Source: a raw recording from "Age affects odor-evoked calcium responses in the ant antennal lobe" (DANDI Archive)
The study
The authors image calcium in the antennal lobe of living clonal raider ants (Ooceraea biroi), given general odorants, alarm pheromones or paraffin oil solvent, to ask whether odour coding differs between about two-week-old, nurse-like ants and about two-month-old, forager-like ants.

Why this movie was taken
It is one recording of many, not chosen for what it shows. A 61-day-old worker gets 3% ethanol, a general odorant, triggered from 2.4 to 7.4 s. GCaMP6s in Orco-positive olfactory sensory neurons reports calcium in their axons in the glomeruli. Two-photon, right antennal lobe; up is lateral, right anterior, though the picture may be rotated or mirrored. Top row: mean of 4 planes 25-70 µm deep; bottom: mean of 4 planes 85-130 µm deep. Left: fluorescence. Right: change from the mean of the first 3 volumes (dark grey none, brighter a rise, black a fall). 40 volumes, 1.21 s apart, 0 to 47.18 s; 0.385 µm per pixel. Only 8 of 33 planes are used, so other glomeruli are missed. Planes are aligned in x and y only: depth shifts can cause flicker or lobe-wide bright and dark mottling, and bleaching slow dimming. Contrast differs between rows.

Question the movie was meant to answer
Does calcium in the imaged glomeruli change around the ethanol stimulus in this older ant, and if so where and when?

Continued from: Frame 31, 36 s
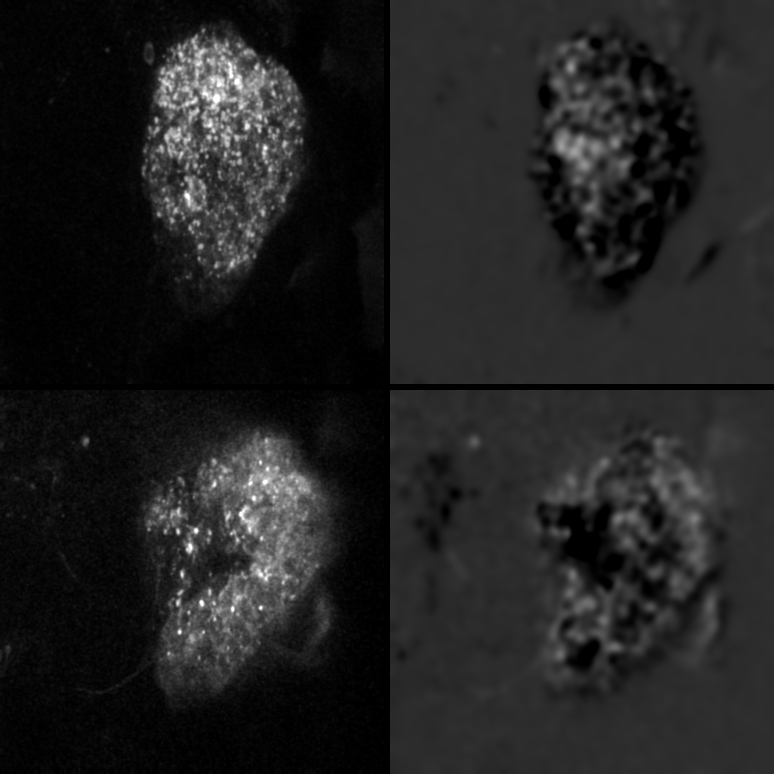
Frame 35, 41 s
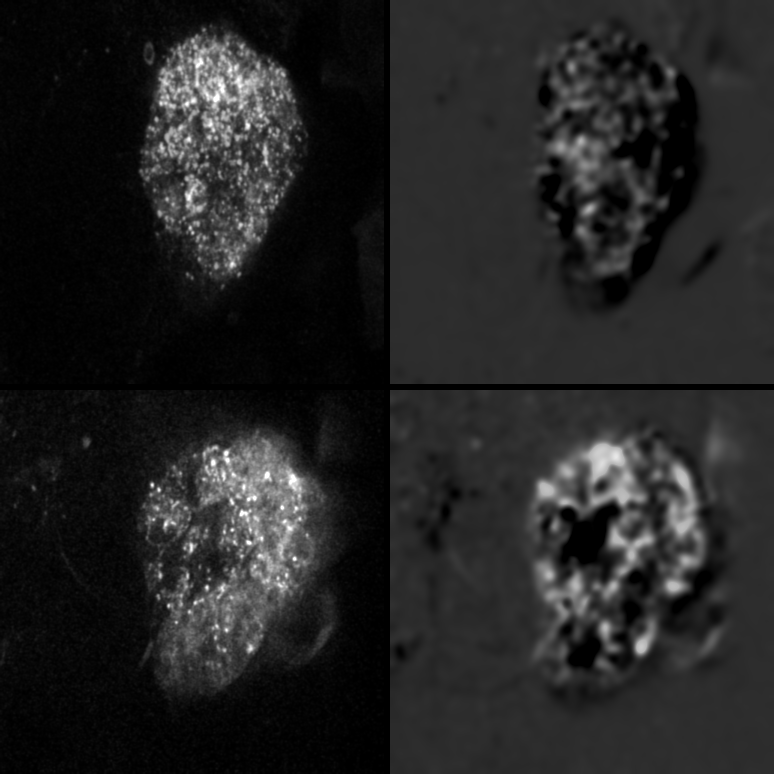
The brain probably moved one way by 39 s and then back deeper in two steps over 40 and 41 s, so the strong late rises in the deep lobe, about 34 s after ethanol ends, are unlikely to be renewed sensory firing. The streak outside the lobe supports this: at 39 s it dims in the deep planes and shows more clearly in the superficial ones, then from 40 s it is lost superficially and by 41 s is sharp again deep, as at 35 s.

As the tissue shifts, puncta fill the deep neuropil and a rounded outline appears within the bright cluster, perhaps one glomerulus. Rises build along the rim and in a glomerulus-sized ring beside the core, as at 35 s. The brightest new patch, at one end of the deep lobe, coincides with newly visible puncta, so displaced terminals explain it better, though local calcium cannot be excluded.

The central superficial rise surges at 38 s, when the superficial neuropil rearranges sharply and falls deepen around it. It then drops at 39 s as that arrangement is lost and only partly recovers by 41 s. Its swings with the surrounding neuropil favour movement over firing in one group of axons. The compact fall beside the cluster and the sparse outside falls persist.

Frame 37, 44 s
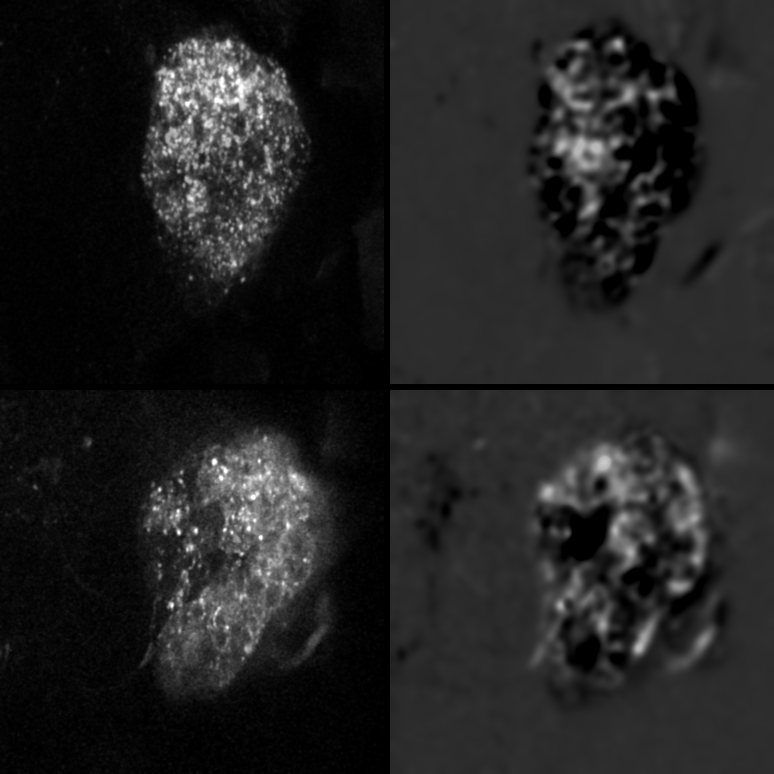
The brain probably moves part of the way back from its 41 s depth, so the sensory axons still show no convincing response some 36 s after ethanol ends. Little shifts by 42 s, apart from a tiny ring beside the superficial lobe disappearing. By 44 s the deep neuropil opens beside the bright cluster, the rounded outline within the cluster is lost and many puncta vanish. A faint trace of the outside streak returns superficially while the streak stays sharp in the deep planes, which suggests an intermediate depth.

The strong rise at one end of the deep lobe shrinks as its puncta thin out, supporting displaced terminals over firing. The ring beside the core blurs into a fuller patch about glomerulus size, but it changes with the same shift.

The central superficial rise strengthens while falls spread along one side. A local calcium rise remains possible, though without any link to odour timing. The fall beside the cluster and the outside falls persist.

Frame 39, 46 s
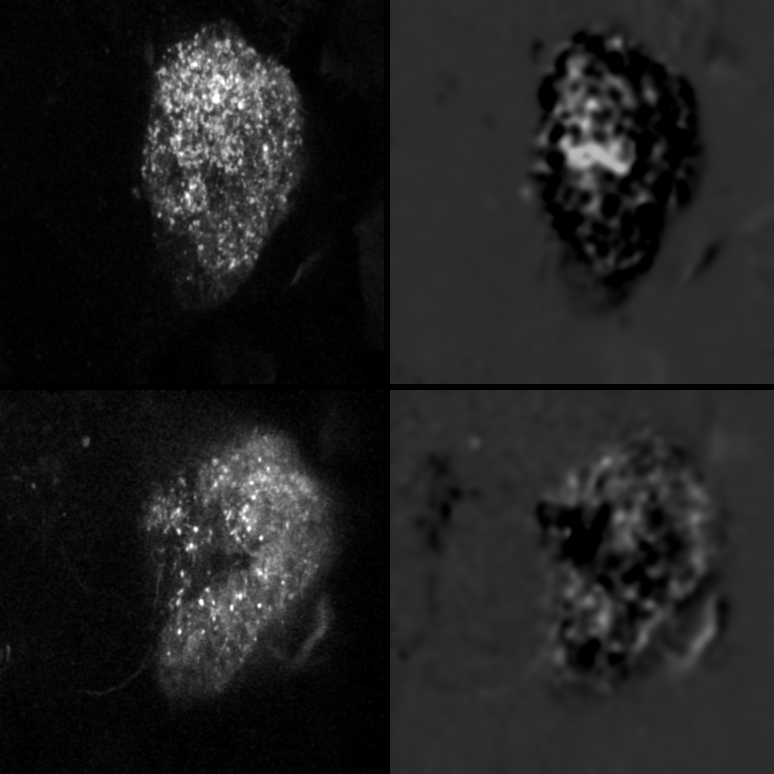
The brain has probably shifted in depth twice in two volumes, nearly 39 s after ethanol ends, and the sensory axons still show no convincing odour response. At 45 s the tiny ring beside the superficial lobe returns and a sharper ring forms beside the deep core, a partial return towards the 41 s arrangement. By 46 s the deep rises, including this ring, collapse together, the fall spreads into the bright cluster, and a longer thin fibre appears outside the lobe, much as at 36 s. Terminals leaving the planes explain this better than many glomeruli falling silent at once.

The central superficial rise loses about two-thirds of its strength at 45 s, then returns as a bright curved band. It swings with the rest of the superficial neuropil, so displaced neuropil remains the likelier source, though local calcium remains possible.

The outside streak sharpens superficially at 45 s while staying visible deep, so it is a poorer guide to direction than I assumed at 35 s; tilt or movement during the scan could contribute. The sparse outside falls persist.

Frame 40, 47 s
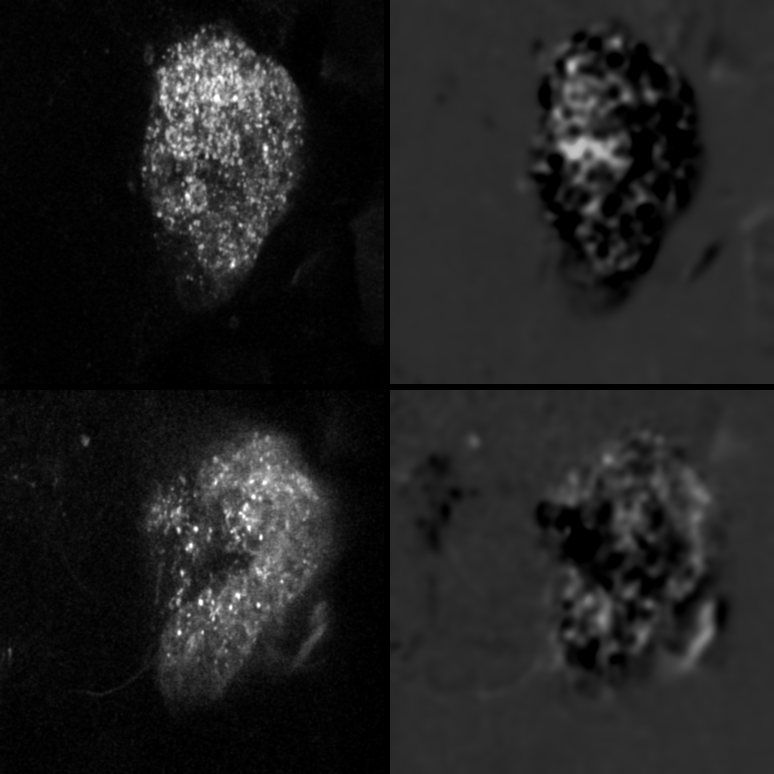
The brain nearly holds its depth for this last volume, and the sensory axons show no new response about 40 s after ethanol ends. The deep core, its puncta and the long thin fibre barely change, although the streak outside the lobe straightens and sharpens, so slight movement continues. The central superficial rise stays in place but changes from a curved band to a more branched shape. Over the whole recording it follows the rearrangement of the surrounding superficial neuropil so closely that this accounts for about nine-tenths of its variation, so displaced neuropil is much likelier than firing. The fall beside the deep cluster and the sparse outside falls persist.

Across the recording, no imaged glomerulus shows a convincing rise locked to ethanol. The one well-timed change is the early brightening outside the lobe, which is probably a calcium response because it was large, appeared in both depth ranges and faded smoothly while the lobe held nearly still. The identity of those processes is unknown. This worker may respond weakly to ethanol, or in glomeruli outside these planes; one trial cannot show that age matters.

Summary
Olfactory sensory neurons carry odour information from the ant's antenna to the glomeruli. Receptors working with Orco open, spikes travel along the axons, and calcium enters the terminals to trigger transmitter release. GCaMP6s reports that presynaptic calcium.

At rest (0 s) the labelled axons already fill the lobe: finely speckled superficial neuropil, and deeper neuropil around a dim core edged by coarse puncta. During ethanol (2.4-7.4 s), no glomerulus-sized group of terminals showed a convincing sustained rise. A sparse branched arbor outside the lobe did brighten, probably with calcium: about 40% above its pre-odour level at 4 s, about 75% at 5 s, and back to that level by 13 s.

Most later changes probably reflect brain movement in depth. The deep neuropil repeatedly opened beside the bright cluster (1, 21, 30 and 36 s) and partly closed again (13 and 23 s), while structures outside the lobe changed too. A central superficial rise recurred from 15 s and was strong at 47 s, unrelated to ethanol timing. Falls beside the deep cluster and in the outside processes persisted, perhaps from displacement, bleaching or lower calcium.

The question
The movie answers this partly. I found no convincing ethanol-locked calcium change in the imaged glomeruli of this older ant; the volumes from about 2 to 13 s bear most directly on this. Changes in the lobe during ethanol were no larger than those without odour, whereas 3-hexanone roughly doubled the signal of one compact patch in the same ant, so a strong response of that kind would have been seen. Sensory terminals did fluctuate in brightness, but rises and falls swapped places as tissue moved, as at 13, 21, 30 and 35-36 s. The central superficial rise (19, 30, 38 and 47 s) came too late and too irregularly to look evoked.

The clear odour-timed change lay outside the lobe, in the unidentified arbor, from 4 to about 12 s. Weak glomerular responses could be hidden, because the baseline itself includes movement, and unsampled glomeruli may have responded. One trial cannot show an age effect.

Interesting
1. The arbor outside the lobe brightened within about one volume of the ethanol trigger, in both depth ranges, while the lobe kept nearly the same position. A second ethanol recording from this ant shows a rise of the same arbor in the same volume, though the brain moved there too; 3-hexanone gave a smaller rise. Confidence in an odour-timed neural response is fairly high; confidence in its identity and in its being specific to ethanol is low. The arbor could be Orco-positive axons that bypass the lobe: in a mosquito, Orco-positive axons from the mouthparts reach the suboesophageal zone (PMC5063964). It could also be other neurons expressing the reporter, and airflow or solvent could drive it. Its later fall below baseline exceeds the lobe's dimming, so displacement probably adds to bleaching. Paraffin oil and air-only trials, plus tracing from the antenna and mouthparts, would test this.

2. The central superficial rise recurred in one place and was strong at 47 s while its surroundings dimmed. It could be slow spontaneous calcium in one group of axons, but movement of the surrounding superficial neuropil accounts for about nine-tenths of its variation, so brighter neuropil entering the planes is much likelier. Confidence in calcium is low. No-odour recordings with a calcium-insensitive second fluorophore would separate the two.

3. The deep cluster and core edge carry coarse, separate puncta, unlike the finely speckled superficial neuropil. A similar coarse cluster lies in the same place in two other ants of this age, so it is probably a consistent anatomical feature. The puncta could be large axon varicosities, bundles cut in cross-section, or reporter aggregates. The difference is fairly clear, though depth may contribute; its meaning is uncertain. Synaptic staining and electron microscopy would show which structures they are.

